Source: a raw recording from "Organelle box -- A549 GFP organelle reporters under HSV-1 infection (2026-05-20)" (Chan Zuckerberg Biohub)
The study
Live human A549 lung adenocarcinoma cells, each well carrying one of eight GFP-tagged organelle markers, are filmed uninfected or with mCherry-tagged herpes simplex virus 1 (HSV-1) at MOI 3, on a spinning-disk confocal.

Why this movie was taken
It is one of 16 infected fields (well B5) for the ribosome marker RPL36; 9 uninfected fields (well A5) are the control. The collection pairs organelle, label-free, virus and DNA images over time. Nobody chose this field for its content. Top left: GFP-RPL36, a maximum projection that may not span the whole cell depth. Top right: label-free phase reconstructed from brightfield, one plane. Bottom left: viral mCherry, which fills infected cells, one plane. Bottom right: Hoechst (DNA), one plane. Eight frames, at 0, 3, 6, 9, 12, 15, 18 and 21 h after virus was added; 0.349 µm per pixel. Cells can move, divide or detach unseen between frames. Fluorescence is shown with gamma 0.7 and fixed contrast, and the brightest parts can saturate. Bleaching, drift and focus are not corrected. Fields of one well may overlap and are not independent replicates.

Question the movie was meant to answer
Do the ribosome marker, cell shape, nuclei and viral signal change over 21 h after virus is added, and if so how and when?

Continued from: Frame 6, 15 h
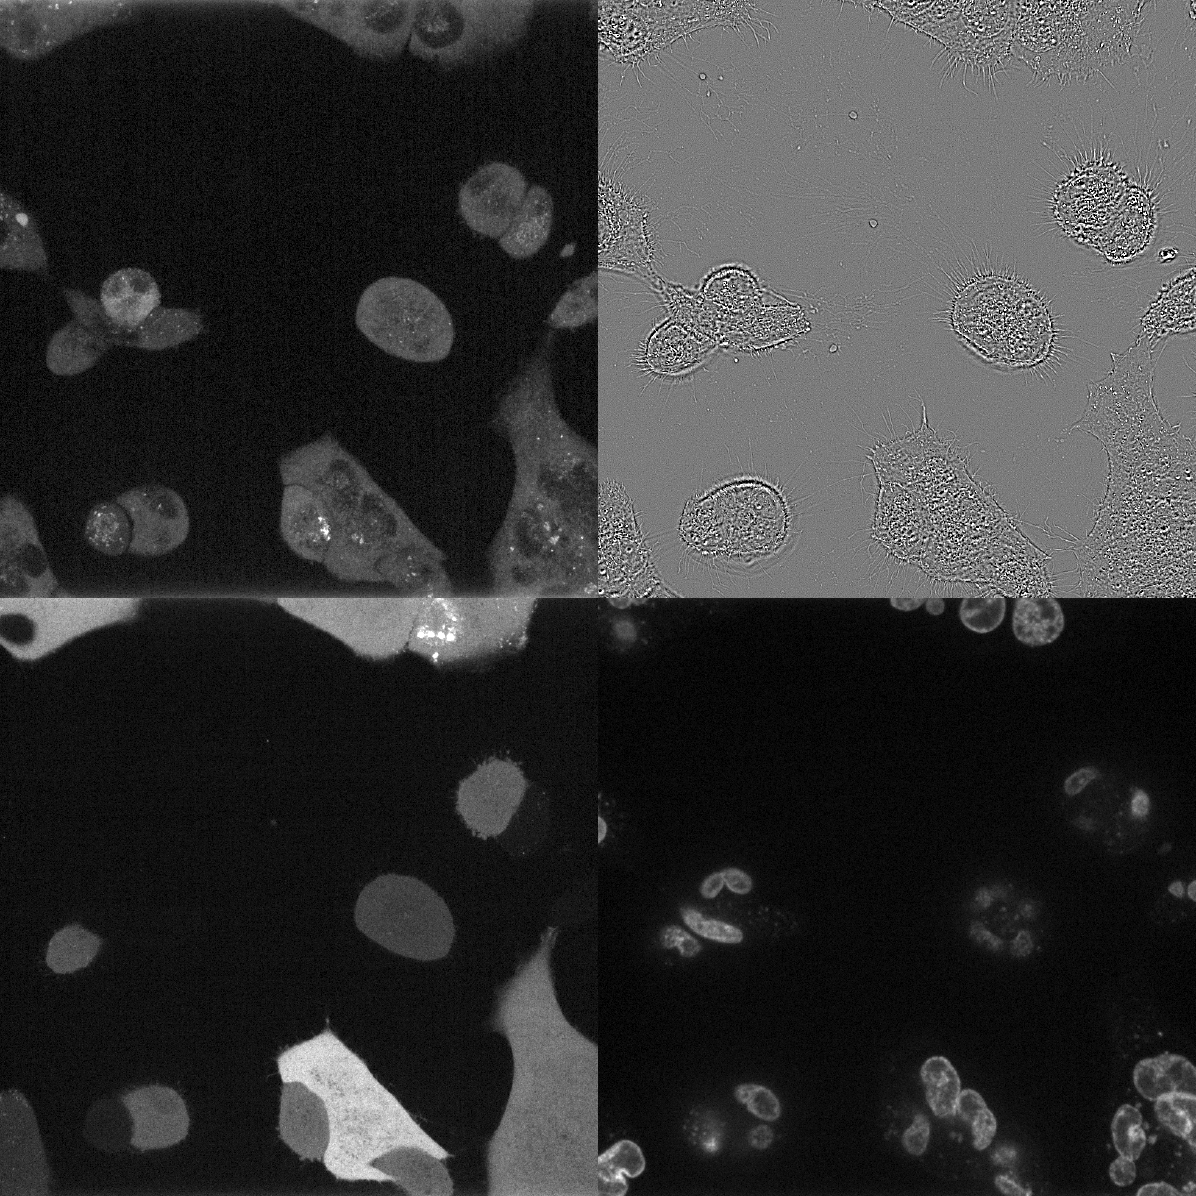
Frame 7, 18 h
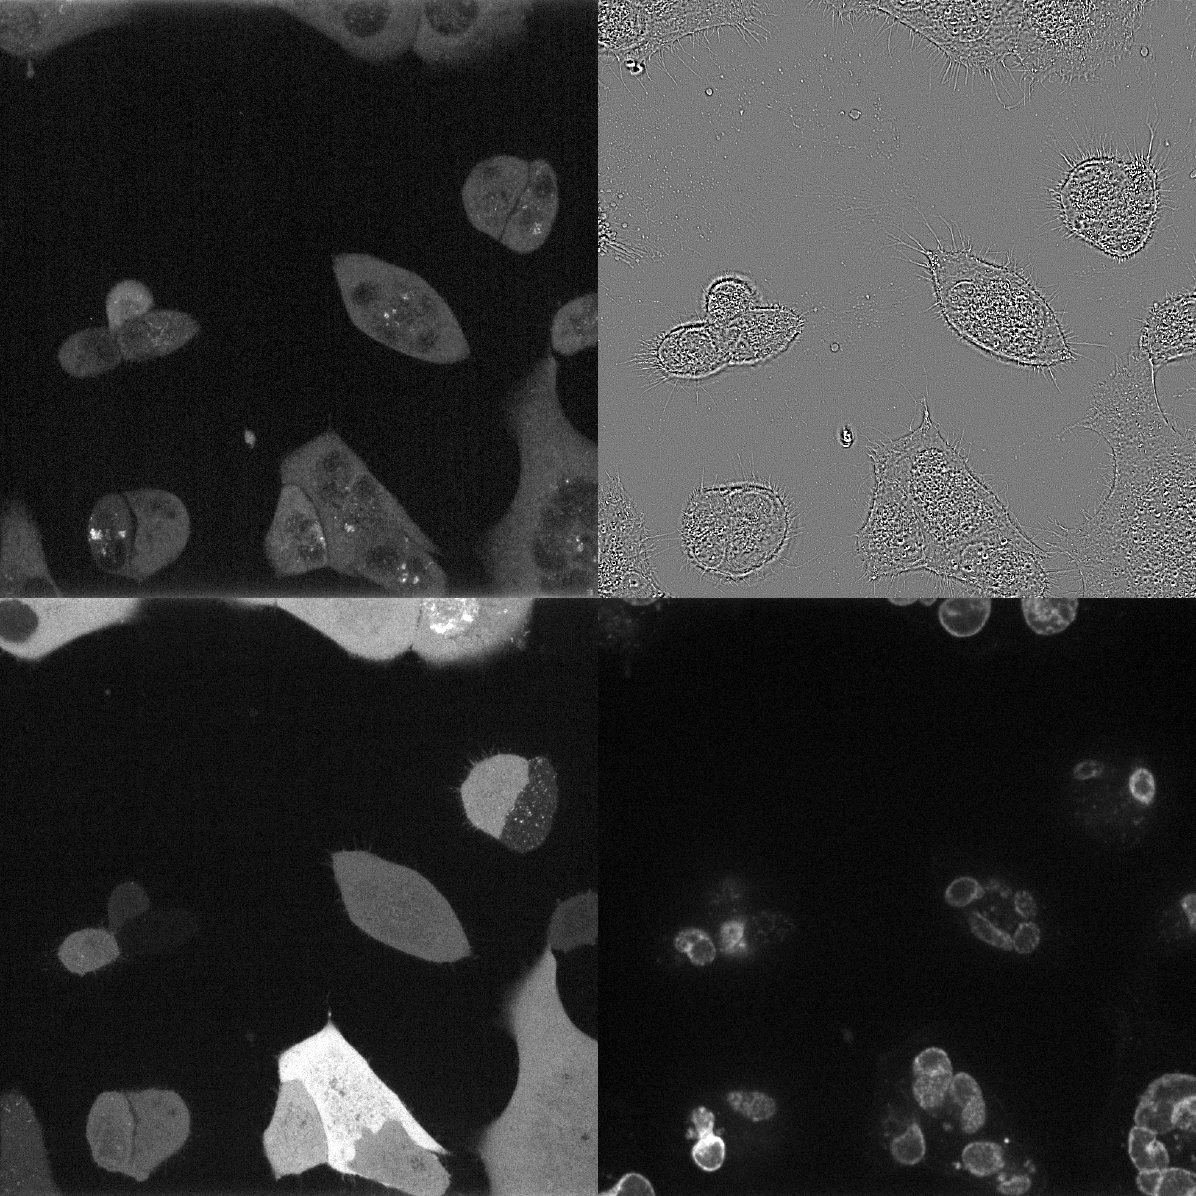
Infection has now reached nearly every visible cell, and one of the last holdouts lost its nucleoli before its reporter appeared. The strongly RPL36-positive rounded cell, whose compact nucleoli had gone by 15 h, now shows faint mCherry, as does its elongated neighbour. This favours infection over stress alone, though sub-threshold virus could already have been present. The order is not fixed, since the first infected cell's left-hand neighbour carried faint mCherry at 12 h with its nucleolus still bright. mCherry also rises in the lower-left partner cell, the right-edge cell and both neighbours of the first infected cell. Sharp steps in mCherry across borders show that most touching cells remain separate, including the upper-right pair, so those two have not fused with each other.

The central oval has re-spread into a spindle, so its rounding was reversible rather than terminal. Flattening brings several Hoechst-rimmed nuclei into focus, matching RPL36-poor patches within one continuous cytoplasm. That strengthens the case for a multinucleate cell, probably a syncytium. Cytoplasmic RPL36 remains but is somewhat dimmer, while it holds steady in uninfected fields. The mCherry-negative left-edge cell has gone, leaving fibres, by withdrawal or detachment.

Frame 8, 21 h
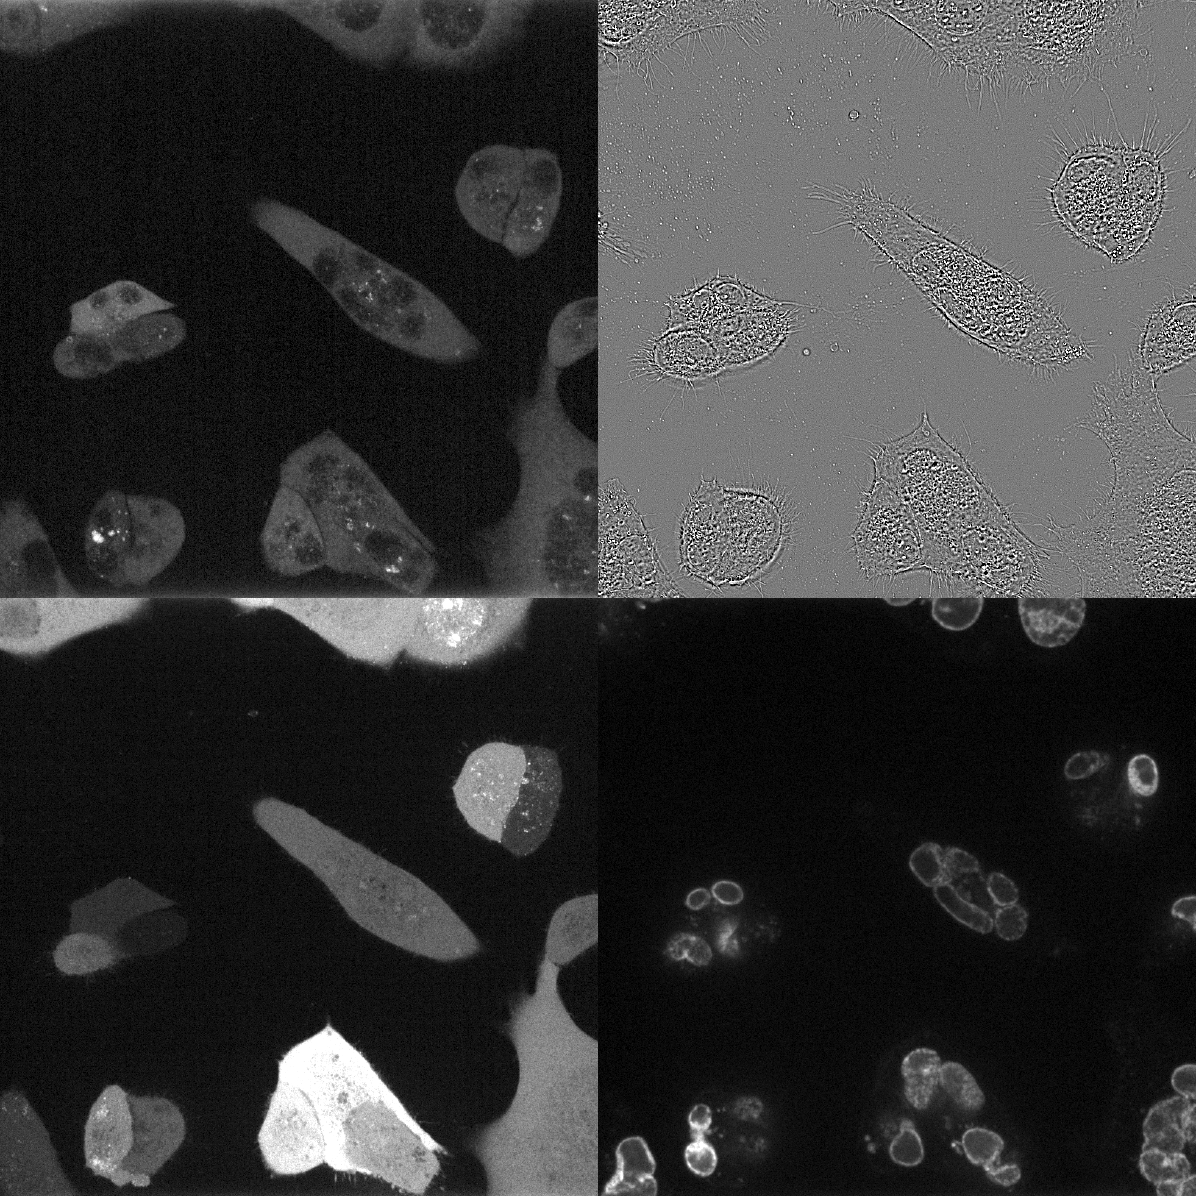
Infection is deepening rather than recruiting new cells, and no cell visibly lyses by 21 h. The strongly RPL36-positive cell has flattened beside its two neighbours, exposing two nuclei with pale, Hoechst-rimmed interiors and little RPL36. Its nucleolar loss was therefore not just an effect of rounding. Its mCherry is still faint, so nuclear remodelling can be well advanced when the reporter is weak.

The multinucleate cell has elongated and spread further, from about 1,270 to 1,810 µm², with a blunt extension away from its clustered nuclei, so adhesion and protrusion still work late in infection. Its mCherry brightness has hardly changed, whereas the right-edge cell has roughly doubled and the first infected cell's already bright left-hand neighbour has risen by nearly half. Reporter level probably tracks each cell's own timing and viral load. Borders persist between touching cells, so fusion is not general here.

mCherry puncta appear in the brighter upper-right cell and gather in one lower-left cell, probably as lysosomal material. Cytoplasmic RPL36 remains in every cell after nucleolar disruption, but is about 30% dimmer across the field than at 0 h, against a fall of at most about a tenth in uninfected fields. Fewer new ribosomes, loss of old ones or less marker synthesis could each cause this, and fluorescence cannot show whether those left are translating.

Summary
RPL36 marks a ribosome assembly line: made in the cytoplasm, built into pre-60S particles in nucleoli, then exported. HSV-1 shares that nucleus and relies on those ribosomes. At 0–3 h the A549 cells show bright nucleoli, diffuse cytoplasmic RPL36 and no viral mCherry, though some nucleoli turn ragged by 3 h. By 6 h one cell expresses mCherry, yet nucleoli have shrunk to about half their area and many cells are retracting, leaving adhesion fibres. By 12 h about three fifths of the remaining cells express virus; in the first infected cell, nucleolar RPL36 has shrunk to spots and then vanished as chromatin forms bright rims, probably around viral replication compartments. At 15–18 h the last bright nucleoli break up and mCherry reaches nearly every visible cell. By 21 h mCherry has deepened unevenly, many nuclei are rimmed, and some cells have re-spread. Cytoplasmic RPL36 remains but dims by about 30%, so the cells probably lose new ribosome assembly while keeping many older ribosomes. Many cells have left the field by withdrawal or detachment, but none visibly lyses.

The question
Yes, all four change. Cell shape and nucleoli change first: cell cover falls from about 80% of the field at 0–3 h to 60% at 6 h, 44% at 9 h and under 30% at 15 h, and nucleolar area halves by 6 h. mCherry appears at 6 h in one cell, fills about a quarter of the cell area at 9 h, two thirds at 12 h and nearly all at 18 h. Nucleolar RPL36 contrast falls from about 7–8 times the nucleoplasm to about 2 by 18–21 h. Nuclear rims begin at 6 h and are common only by 18–21 h. Two uninfected fields show none of this: their cells divide and close gaps (cover rises to over 90%), nucleoli keep their size and contrast, and cytoplasmic RPL36 changes little. Two other infected fields of the same well repeat the order. Infection, rather than culture stress, imaging or bleaching, is therefore the likely cause, even of retraction in cells still mCherry-negative. The control is a different well, fields of one well are not independent, and three-hour gaps and single planes limit timing.

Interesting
1. Nucleoli shrink, and cells retract, hours before most cells show mCherry, and not in uninfected fields. In single cells the order varies: the strongly RPL36-positive cell loses its compact nucleoli by 15 h and gains mCherry only at 18 h, whereas the first infected cell's left-hand neighbour carries faint mCherry at 12 h with its nucleolus intact. Early nucleolar change may need little viral expression, and complete loss may follow later steps. In other work, several viral routes redistribute nucleolar proteins, some through UL24 and some not [PMC3019417]. Moderate confidence. Test: image every 15 minutes, stain ICP4, ICP8 and nucleolin, and block viral DNA replication with acyclovir.

2. The contracted cluster becomes one smooth, mCherry-positive oval by 12 h, then a spindle holding several nuclei by 21 h. This could be local virus-driven fusion, or a cell already multinucleate or with lobed nuclei. Another infected field of the well also forms a large cell with many nuclei and even mCherry, but sharp mCherry borders elsewhere argue against general fusion. Low to moderate confidence. Test: mix cells carrying two cytoplasmic colours, with membrane labelling and a fusion-defective gB mutant.

3. The first infected cell's nuclei, strongly rimmed at 12 h, look more filled and mottled from 15 h to 21 h. Chromatin or viral DNA may be reorganising late, or focus may have shifted. Low confidence. Test: Hoechst z-stacks with lamin and EdC-labelled viral DNA.

